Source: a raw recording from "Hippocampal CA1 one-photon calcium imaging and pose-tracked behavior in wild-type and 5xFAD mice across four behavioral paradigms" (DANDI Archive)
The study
The authors imaged dorsal CA1 in wild-type and 5xFAD (Alzheimer's model) mice in open fields and a contextual fear task, some after saline or the NMDA-receptor blocker MK-801. The collection was made for asking how CA1 cells represent place, movement, objects and context across days, genotypes and treatments.

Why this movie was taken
It is one routine recording of many, not chosen for what it shows. Wild-type female F48, 13 months, moves freely in a round 98 cm arena on day 3 of 3, one day after saline; no injection today. GCaMP6s brightens as calcium rises in active neurons. Left: fluorescence, fixed contrast. Right: local rise above each pixel's 30th percentile, diffuse background removed, black 0 to white +29.7%; field-wide changes show only on the left. The 59.43 s clip (178 frames, about 0.34 s apart, each averaging 10 raw frames) starts 106 s into the session. Pixels are 2.45 µm. Scored behaviour: by the wall throughout; speed 0 until 44 s, 2-3 cm/s at 44-48 s, 12 at 48-50 s, 7 at 50-52 s, then falling to 0. Lossy compression leaves blocky texture; motion was corrected by the authors, bleaching was not corrected by us. The lab log marks the session as non-standard; imaging ended early, after this clip.

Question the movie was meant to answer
Which CA1 cells change in calcium signal, when and where in the field, and does this relate to the mouse's movement?

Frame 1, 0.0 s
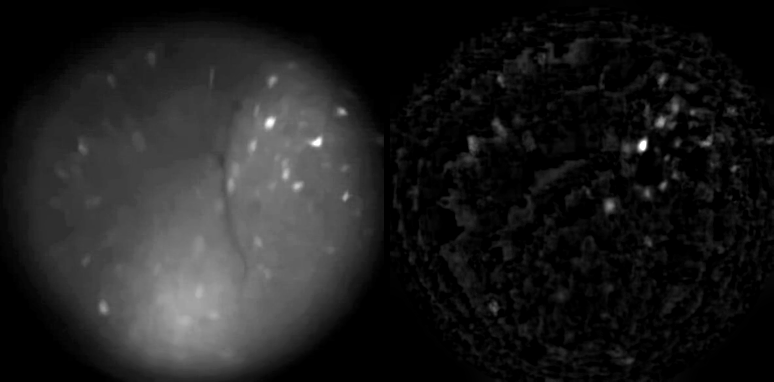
The system is a sheet of neurons in dorsal CA1 of an awake, freely moving mouse, probably mostly pyramidal cells, although the CAG promoter driving the sensor also works in other cell types. These cells receive input from CA3 and entorhinal cortex. When one fires a burst, calcium enters through voltage-gated channels and binds GCaMP6s, which brightens within a fraction of a second and fades over a second or more, so fluorescence is a slow trace of spiking. In other work, many CA1 cells fire at particular places during running, whereas during rest groups reactivate briefly in sharp-wave ripples, too fast to resolve here. The recording will test whether activity changes when this mouse, so far still by the wall, starts to walk.

At present a sparse subset is active, as expected for CA1. Calcium is most clearly raised in a cluster on one side of the dark, curving vessel, whose haemoglobin absorbs light. The strongest local rise, about 29%, is in a cell of only modest raw brightness. The two brightest somata are up by less, about 16% and 11%, and another bright soma not at all, so raw brightness mostly reflects strong expression or sustained calcium. The broad glow around the somata is probably out-of-focus neuropil and cells. Uneven expression or focus could also explain why so few cells appear opposite the cluster.

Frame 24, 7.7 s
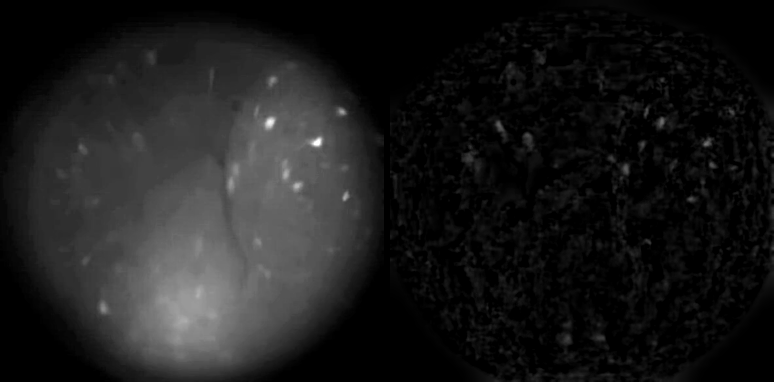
CA1 cells first take turns and then many rise together, all while the mouse sits still by the wall, so activity here does not depend on walking. The cell that led at the start has lost most of its rise by 1.3 s, after which a neighbour peaks near 2.7 s and another near 3.7 s. From about 4.4 s a cell beside the vessel is raised for at least the third time, and at 5.4-5.7 s a chain of cells along the vessel, others in the cluster and a few across the field are raised at once, the first cell strongest again. About 25 cells then exceed 5%, against 9-14 just before. This looks like shared drive reaching many cells, with no consistent direction that would suggest a spreading calcium wave.

The whole-field glow swells by roughly 12-19% with the group. Resting bright somata keep their width and contrast, so brighter light or a focus shift is an unlikely cause, and out-of-focus neuropil is more plausible. Ripple-associated reactivation or a moment of arousal could drive the event, but this is a guess without electrical recording. By 7.7 s most of the group is quiet again, with weak rises mainly elsewhere.

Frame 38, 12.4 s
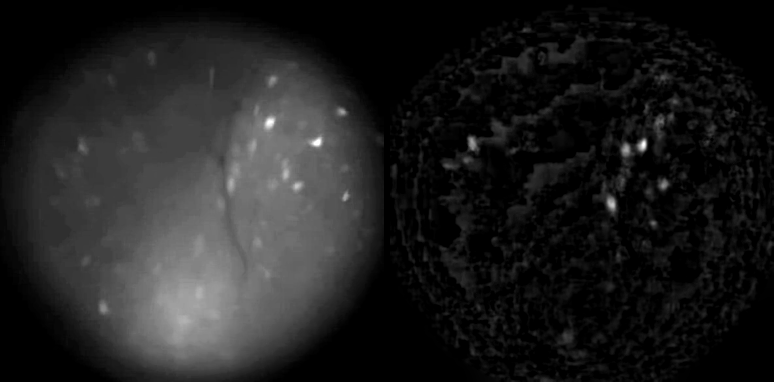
Several CA1 cells raise their calcium nearly together after a quieter spell, still without walking. From 7.7 to 9.4 s, activity is mostly weak rises opposite the main cluster, plus one cell near the vessel that peaks at 8.4 s and is fading a second later. By 11.8 s only a few dim cells stand out. Then, within about 0.7 s, two neighbours beside the vessel, a cell against the vessel wall, another deeper in the cluster and one far across the field are all raised.

This suggests a shared input that recruits a small scattered set of cells, probably with bursts closer together than this sampling can order. A ripple-related population event during immobility would fit but is not shown. The whole-field glow also climbs by over 10% from its low near 11 s, as it did with the larger group at 5-6 s. The tissue stays in register and the vessel keeps its contrast, so this is more likely pooled neuropil activity than a shift of focus, and the glow and the somata probably report the same rise in drive.

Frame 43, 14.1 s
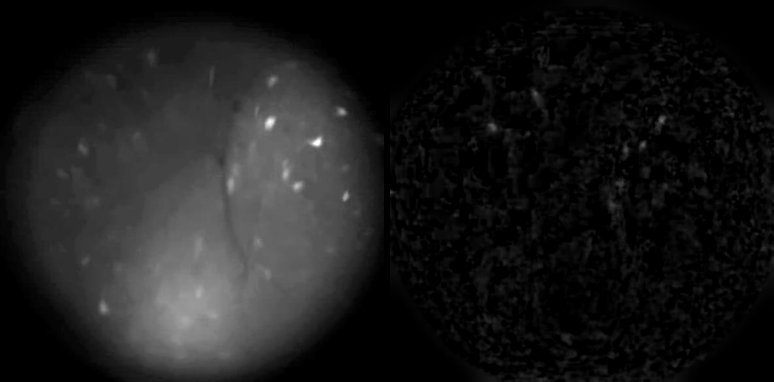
The scattered group that rose together now winds down, and two further cells join late. The pair beside the vessel, the cell against the vessel wall and the far cell all dim from 12.4 s. Most are faint by 14.1 s, as expected when bursts stop, calcium is cleared and GCaMP6s slowly releases it.

Opposite the main cluster, one cell lights up by 12.8 s and a neighbour by 13.1 s, just as the far cell fades. Each has a bright end, probably the soma, and a thin, curving tail. The two tails run roughly parallel, so they are probably apical dendrites of pyramidal cells seen obliquely, filled with calcium by back-propagating or dendritic spikes; interneuron processes are also possible. The first tail fades before its soma end, and both cells are weak by 14.1 s.

The recruitment is therefore staggered over about a second, longer than a single typical ripple. The diffuse patches disappear by about 13.4 s, but these sharply shaped, separately timed responses are unlikely to be focus shifts.

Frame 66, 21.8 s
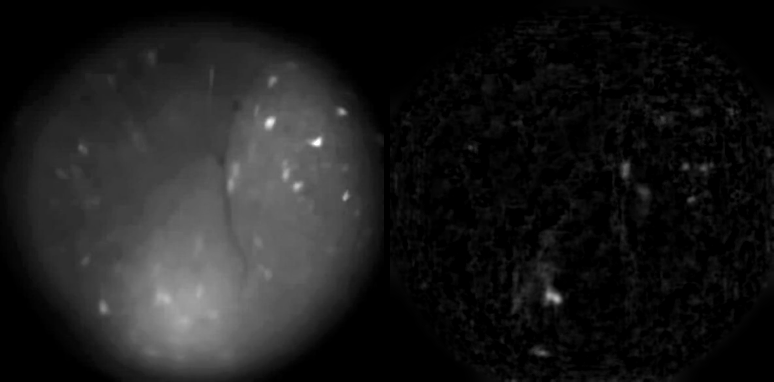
Resting CA1 goes through another brief wave of recruitment, then a lull, and then activity moves to a different set of cells, all without walking. From 15.4 to 16.1 s several cells in the cluster beside the vessel and two across the field are raised together; by 16.8 s only one remains strong, while an elongated cell opposite, probably one of the tailed pair, is weakly raised. A small cell in the cluster rises alone near 17.5 s, and by 19.1 s nearly everything is quiet. This again suggests short shared drive rather than sustained firing. The whole-field glow rises by about 10% with the wave, as in the earlier groups.

At 20.1-20.8 s two cells near the vessel respond moderately, one after the other; the second, against the vessel wall, peaks at 20.8 s near 17% and is still fading at 21.8 s. By then a previously quiet cell within the bright glow gives the strongest response, clear even in raw fluorescence, so it probably fired a strong burst. The hazy plume beside it could be its dendrites or out-of-focus neuropil.

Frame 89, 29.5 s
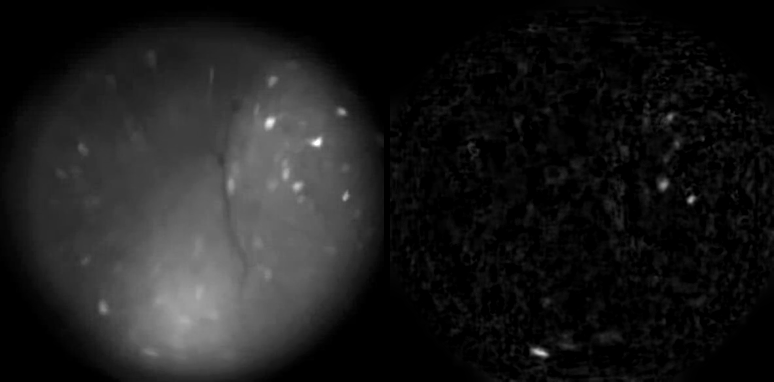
CA1 keeps rotating activity through its resting network: one more group event, then mostly single cells taking turns, with the mouse still immobile. At 22.8-23.2 s several cells along the vessel and in the main cluster are raised together, and by 24.5 s almost all are quiet, which again fits a brief shared drive.

The strong cell within the bright glow fades more slowly, leaving a weak trace to about 25.5 s, while its plume is gone by 23.2 s. Its last signal sits slightly to one side, so an adjoining cell may also have fired.

A different cell beside the vessel's far end then responds strongly at 25.2-25.5 s and is dimmer by 26.9 s. A small cell in the cluster lights up abruptly at about 26 s, partly fades by 28.9 s and recovers by 29.5 s, probably from renewed spiking, as a cluster neighbour joins. An elongated cell at the glow's rim, weakly raised at 21.8 s, responds far more strongly from 27.5 s, by at least 29%, and stays raised at 29.5 s. Response size therefore varies within a cell, plausibly with the number of spikes per burst.

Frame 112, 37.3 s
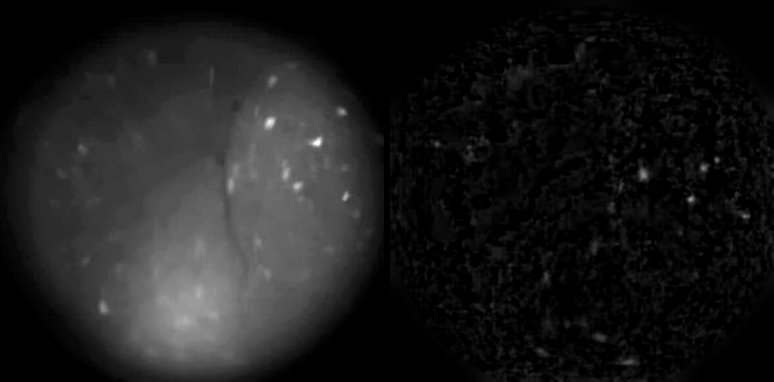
CA1 keeps handing activity between small sets of cells while the mouse stays still, but one small cell in the main cluster is drawn in repeatedly. It is quiet at 30.9 s, gives the strongest response of this interval at 32.2 s, fades to almost nothing by 34.6 s, then is raised again from about 35.6 s and at 37.3 s. It is probably firing repeated bursts, either because it is unusually excitable or because its inputs keep recurring. Its larger neighbour peaks just before it near 32 s and is still raised at 33.6 s, but does not join at 35.9 s, so their partnership is loose.

Opposite the cluster, a cell with a thin tail, probably a dendrite, responds briefly at about 32 s. After the near-silence at 34.6 s, several cells along the vessel rise together within a third of a second, at 34.9 s, and peak at 35.3 s, again suggesting brief shared drive; by 37.3 s they have largely faded and another cluster cell leads. The elongated cell at the glow's rim declines over several seconds, longer than one burst would usually leave, so it probably kept spiking at a falling rate.

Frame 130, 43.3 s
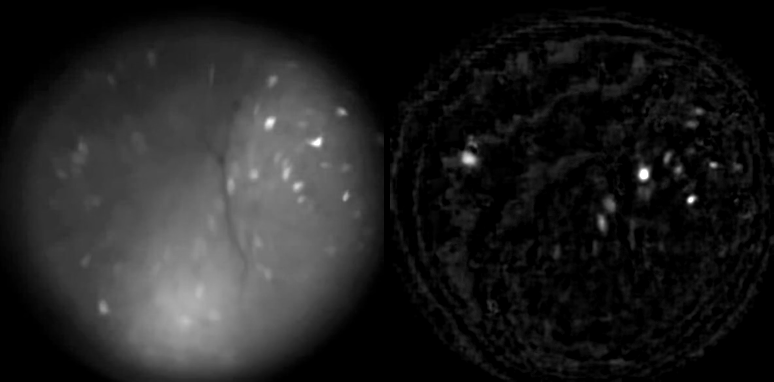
Resting CA1 builds to one of its strongest group events so far at 43.3 s, just before the scored start of walking at 44 s. A cluster cell beside the vessel, already raised at 37.3 and 38.3 s and only modestly afterwards, now responds strongly enough to show in raw fluorescence. A far cell across the field, two cells on the other side of the vessel, the small bright cluster cell and others rise with it. The whole-field glow has begun to climb as well, by 5-10% in a third of a second. The timing might reflect arousal or preparation to move; in head-fixed mice, arousal during immobility raises theta and recruits some CA1 place cells (PMC13400744). Similar groups fired earlier without walking, however, so this one event cannot link them.

Earlier, the small bright cluster cell bursts again at 37.6-39 s. The far cell rises from 38.3 s, and its neighbour joins by 38.9 s. A third cell then lights up with a broad streak, probably an obliquely seen dendrite or out-of-focus neuropil, which is largely gone by 40.3 s, while a different cluster cell leads from 39.6 s.

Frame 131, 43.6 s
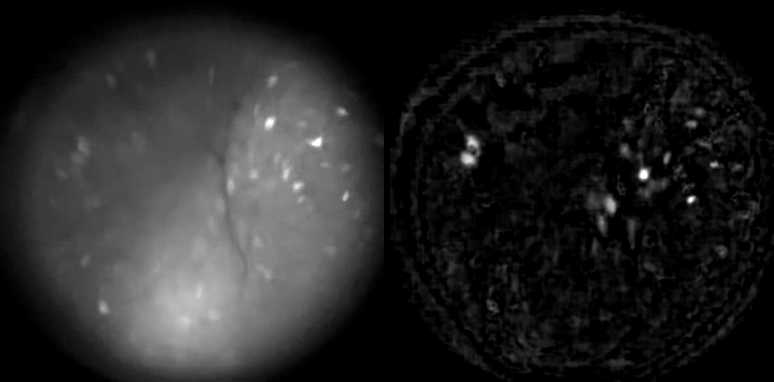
The group event is still unfolding in CA1, with recruitment continuing in some cells as others begin to decline. The far cell stays raised and its immediate neighbour now joins it strongly, as this pair did at 39.3 s, so the two may share input, although overlapping light could exaggerate their coupling. Across the vessel from the cluster, one of the two raised cells strengthens while the other does not, which suggests separate burst timing. The leading cluster cell and the small bright cluster cell remain strongly raised.

Meanwhile the number of cells above 5% jumps from 14 to 24, and the broad glow brightens on both sides of the vessel, by roughly 10-25% in a third of a second. Resting bright somata barely change in contrast, so brighter illumination is unlikely; pooled calcium in out-of-focus neuropil and cells is the likelier source. Speed is scored only in 2-s means and none is recorded yet, so this surge slightly precedes scored walking and may accompany arousal or head movement that the score does not capture.

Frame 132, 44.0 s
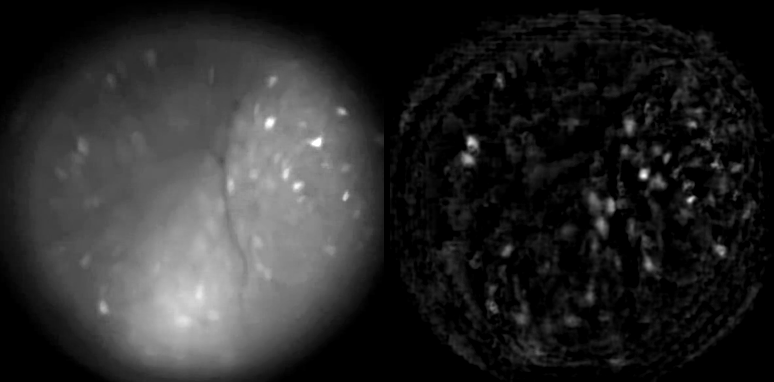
CA1 shifts from a few strongly raised cells to many moderately raised ones, just as walking is first scored. The far pair, the leading cluster cell and the small bright cluster cell all begin to dim, as expected when bursts end and calcium is cleared. Meanwhile modest rises appear on both sides of the vessel, in cells beside its far end, at the cluster's outer edge, within the bright glow and in cells across the field, so that about 40 cells now exceed 5%.

The broad glow is now a quarter to nearly a half brighter than one second earlier, everywhere in the field. Well-defined resting somata keep their width, position and contrast against it, which argues against brighter illumination and against a large tissue or focus shift, at least within the cluster; a local shift on the dimmer side of the field cannot be excluded. Pooled neuropil calcium is the better explanation. Movement onset could bring arousal and theta-related input that drives both neuropil and weakly recruited cells, but that cause is a guess. In other mice, CA1 calcium events also become more frequent from rest to running (PMC10641898).

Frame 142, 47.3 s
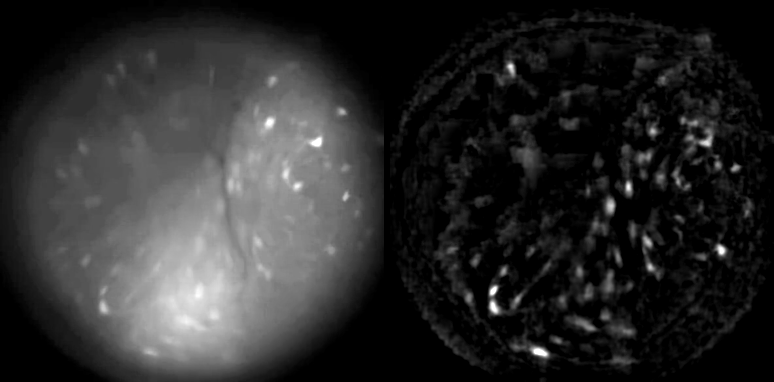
Once slow walking begins, CA1 recruits strong, sustained responders on top of broad, weaker activity. By 44.3 s a previously quiet cell at the glow's outer edge is strongly raised, and at 44.7-45.0 s a thin process runs from it to a weaker spot. That process, probably a dendrite carrying calcium, fades by 45.7 s while the soma stays raised. The adjoining bright soma strengthens steadily, and by 46.7 s a straight process well over 100 µm long appears beside it and is still there at 47.3 s. A cell at the cluster's margin, quiet at rest, also becomes strong and stays so. The elongated cell at the glow's rim, which burst at rest near 28 s, is again very strong from 45.7 s, even in raw fluorescence. Responses lasting two seconds or more suggest repeated bursts, perhaps place- or movement-related, but one walking bout cannot show that.

The far pair fades by about 45.7 s. Cells above 5% increase from about 40 to over 60, and the glow stays about a third or more above its resting level, consistent with higher network drive. Many late rises are streaks pointing roughly toward the middle of the field, which oblique dendrites or off-axis lens blur could produce. Compact resting somata stay equally sharp, so a focus shift is unlikely to be the main cause.

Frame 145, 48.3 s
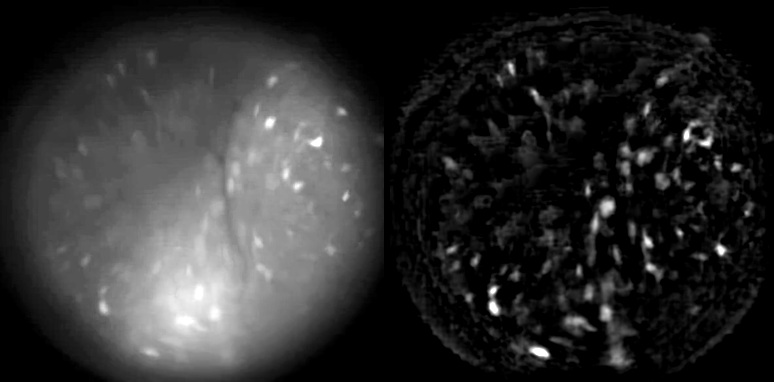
CA1 recruits more cells as the mouse goes from slow walking to its fastest scored movement, while several earlier responders stay raised. Cells above 5% rise from about 61 to 77, and the glow climbs to about half above its resting level. The pair at the glow's outer edge, the elongated rim cell and the cell at the cluster's margin remain strong, which suggests continued bursting, although the first member of the pair is already declining. The straight process beside the pair has almost gone by 48.0 s, as expected if it cleared calcium sooner than the somata.

Across the vessel from the cluster, a thin, branching process emerges by 48.0 s and persists, visible even in raw fluorescence. It is probably a dendrite carrying calcium, but an interneuron process is possible. In the cluster, a hook-shaped structure beside the brightest soma lights up within one frame at 47.7 s, also in raw fluorescence; that abrupt onset fits a separate neuron or dendrite firing a burst. Broader, rounder bodies rise by 48.0 s, and a cell beside the vessel broadens as an elongated neighbour joins it.

Faster running could increase excitatory drive. The rounder bodies are probably active cells above or below focus, since nearby compact somata stay as sharp as at rest.

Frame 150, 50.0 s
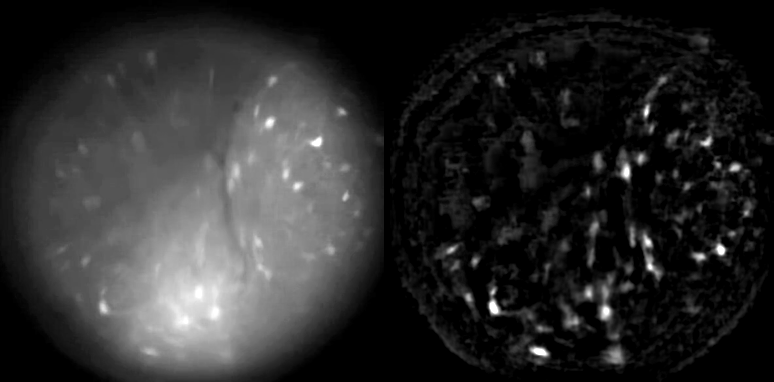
CA1 stays close to its most active state through most of the fastest scored running, while its membership turns over and starts to narrow near the end. Cells above 5% hold at 70-77 until 49.7 s and fall to about 63 at 50.0 s; the glow follows, peaking at 48.3-49.4 s. At this scale activity broadly accompanies speed, although speed is known only in 2-s means and GCaMP6s lags spiking. The round body beside the vessel fades between 48.3 and 49.0 s, while the lower end of its elongated neighbour peaks as it goes and then weakens. These are probably two cells with separate burst timing, although a soma-dendrite arrangement is possible. The branching process across the vessel is mostly gone by 49.0 s, and the hook beside the brightest soma fades over about two seconds, as after one burst.

Meanwhile, an elongated cell near the cluster's outer edge peaks at 49.0-49.4 s, and a cell against the vessel, which also fired at rest, becomes very strong at 49.7-50.0 s. The glow-edge pair, of which the second member now dominates, the elongated rim cell and the cluster-margin cell remain raised, so they have probably kept bursting; place-related drive could explain this, but one run cannot establish it.

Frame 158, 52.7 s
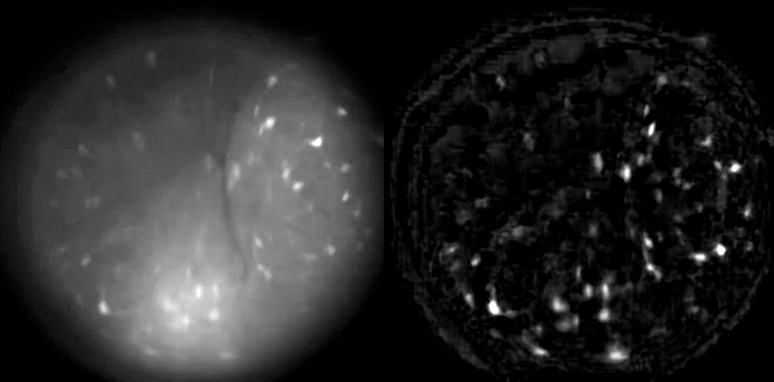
CA1 keeps reshuffling its active cells as the mouse slows from its run, so activity outlasts the fastest movement but its membership changes. The second member of the glow-edge pair and the cell at the cluster's margin stay strongly raised, and neighbouring cluster cells strengthen by 51.0 s and hold. The first member of the pair has faded to about a tenth above baseline, and the elongated rim cell declines gradually, as expected if their burst trains have ended. A narrow cell at the cluster's inner edge lights up by 50.7 s and is still strong at 52.7 s. The cell against the vessel dips from 51.0 to 51.7 s, then recovers by 52.4 s, probably through renewed bursting.

Across the vessel, an elongated process loses most of its signal by 52.4 s. Within the bright glow, a new cell appears at 52.7 s, visible even in raw fluorescence. The glow falls as the mouse decelerates, which fits declining drive, but not smoothly: cells above 10% rise from about 29 at 51.0 s to 42 at 51.7 s and then drop back. This brief re-recruitment runs through several separate cells in the cluster and along the vessel, so it is probably another pulse of shared input during slowing.

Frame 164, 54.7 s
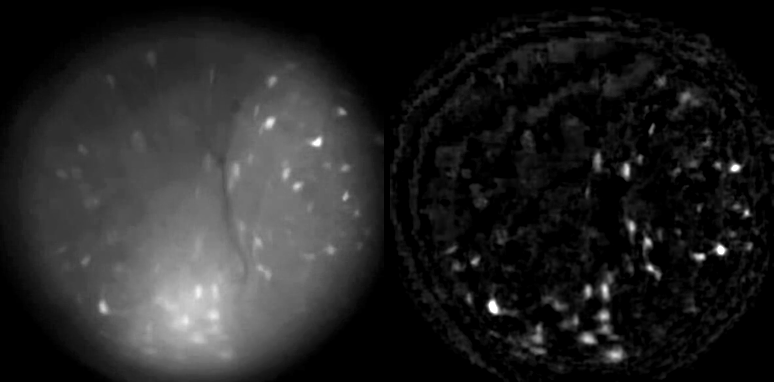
CA1 passes activity to a few new cells as the mouse slows toward a stop, while several cells active during the run keep a raised signal. A previously weak cell beside the lower part of the vessel begins to rise at 53.1 s, peaks near 53.7 s and has lost about a third of its rise by 54.7 s. Its signal becomes elongated along a thin extension at 53.7-54.1 s, probably calcium in a dendrite seen obliquely, and the rapid rise with slower decay fits one short burst followed by calcium clearance.

Within the bright glow, the cell that appeared at 52.7 s is strongest at 53.1 s, then fades as an adjoining spot, where signal also lingered near 24.5 s, rises. The narrow cell at the cluster's inner edge declines to about 10% by 54.7 s. In contrast, the glow-edge cell and the cluster-margin cell persist, so stopping does not silence all run-active cells at once; continued bursting is likely.

From 54.4 s, new spots appear in the glow's lower part and strengthen quickly while the broad glow falls, so they are probably newly active cells.

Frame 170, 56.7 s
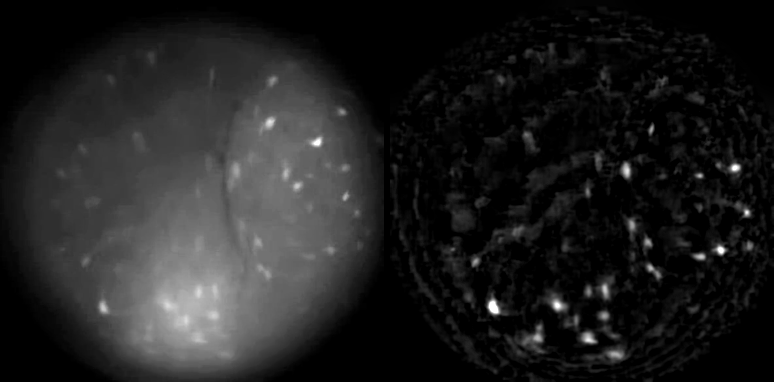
CA1 fires one more small group of cells as the mouse comes to rest, so the end of the run brings a gradual handover with no abrupt silence. Active area dips at 55.1 s, then rises by about a quarter at 55.4-55.7 s. The cell beside the lower vessel that responded at 53.7 s rises again with its thin extension and is fading by 56.4 s, as expected for a second short burst, and the narrow cell at the cluster's inner edge also recovers at 55.4-55.7 s. Within the bright glow, the cell that first burst at 53 s, found at the same place, climbs from a faint smear at 55.7 s to a compact peak at 56.1-56.4 s, visible even in raw fluorescence. Several cells therefore burst twice within about three seconds, which suggests their inputs recur as the mouse stops.

The spots in the glow's lower part peak at 55.4 s; one is nearly gone by 56.7 s while two stay strong, which favours cell activity over a passing focus shift. A soft, elongated patch across the vessel from the cluster, also raised at 52.4 s, returns at 55.4 s and could be an out-of-focus cell or dendrites. The glow-edge cell and the cluster-margin cell remain raised, so they are probably still bursting at low speed; their activity is not tied simply to running.

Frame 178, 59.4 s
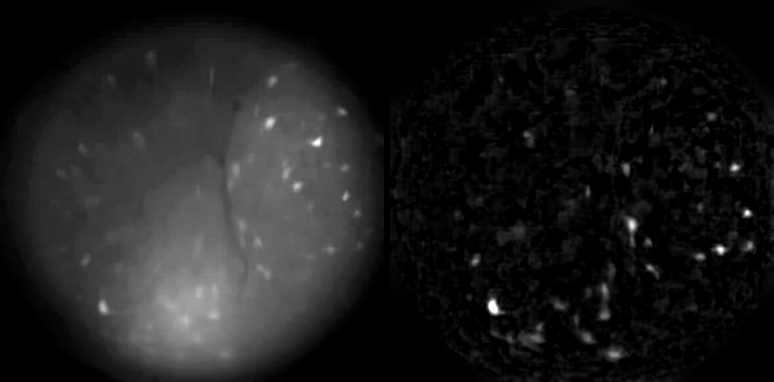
CA1 activity thins out as the mouse comes to rest, mostly by gradual decay, while a few cells keep bursting. The cell within the bright glow that peaked near 56.4 s is clearly dimmer by 57.8 s and leaves only a weak trace, as expected when a burst ends, calcium is cleared and GCaMP6s releases it. The spots in the glow's lower part and a cell against the vessel fade more slowly. The raw glow falls back to its resting level, consistent with neuropil drive ending, yet about 25 cells still exceed 5%, against 1-9 in most of the earlier rest. Cell-by-cell activity therefore outlasts the broad signal.

Against this decline, the cell beside the lower vessel is weak at 57.8 s, rises again with its thin extension by 58.4 s and is strong at 59.1-59.4 s, probably its third burst since 53 s. The glow-edge cell barely fades, even in raw fluorescence, and the cluster-margin cell weakens only modestly.

Overall, CA1 was active at rest, and the run brought longer-lasting responses in changing cells, some outlasting it. One bout cannot separate speed, place and arousal. Tissue movement is unlikely to explain the main changes, since compact resting somata stayed sharp and in place.

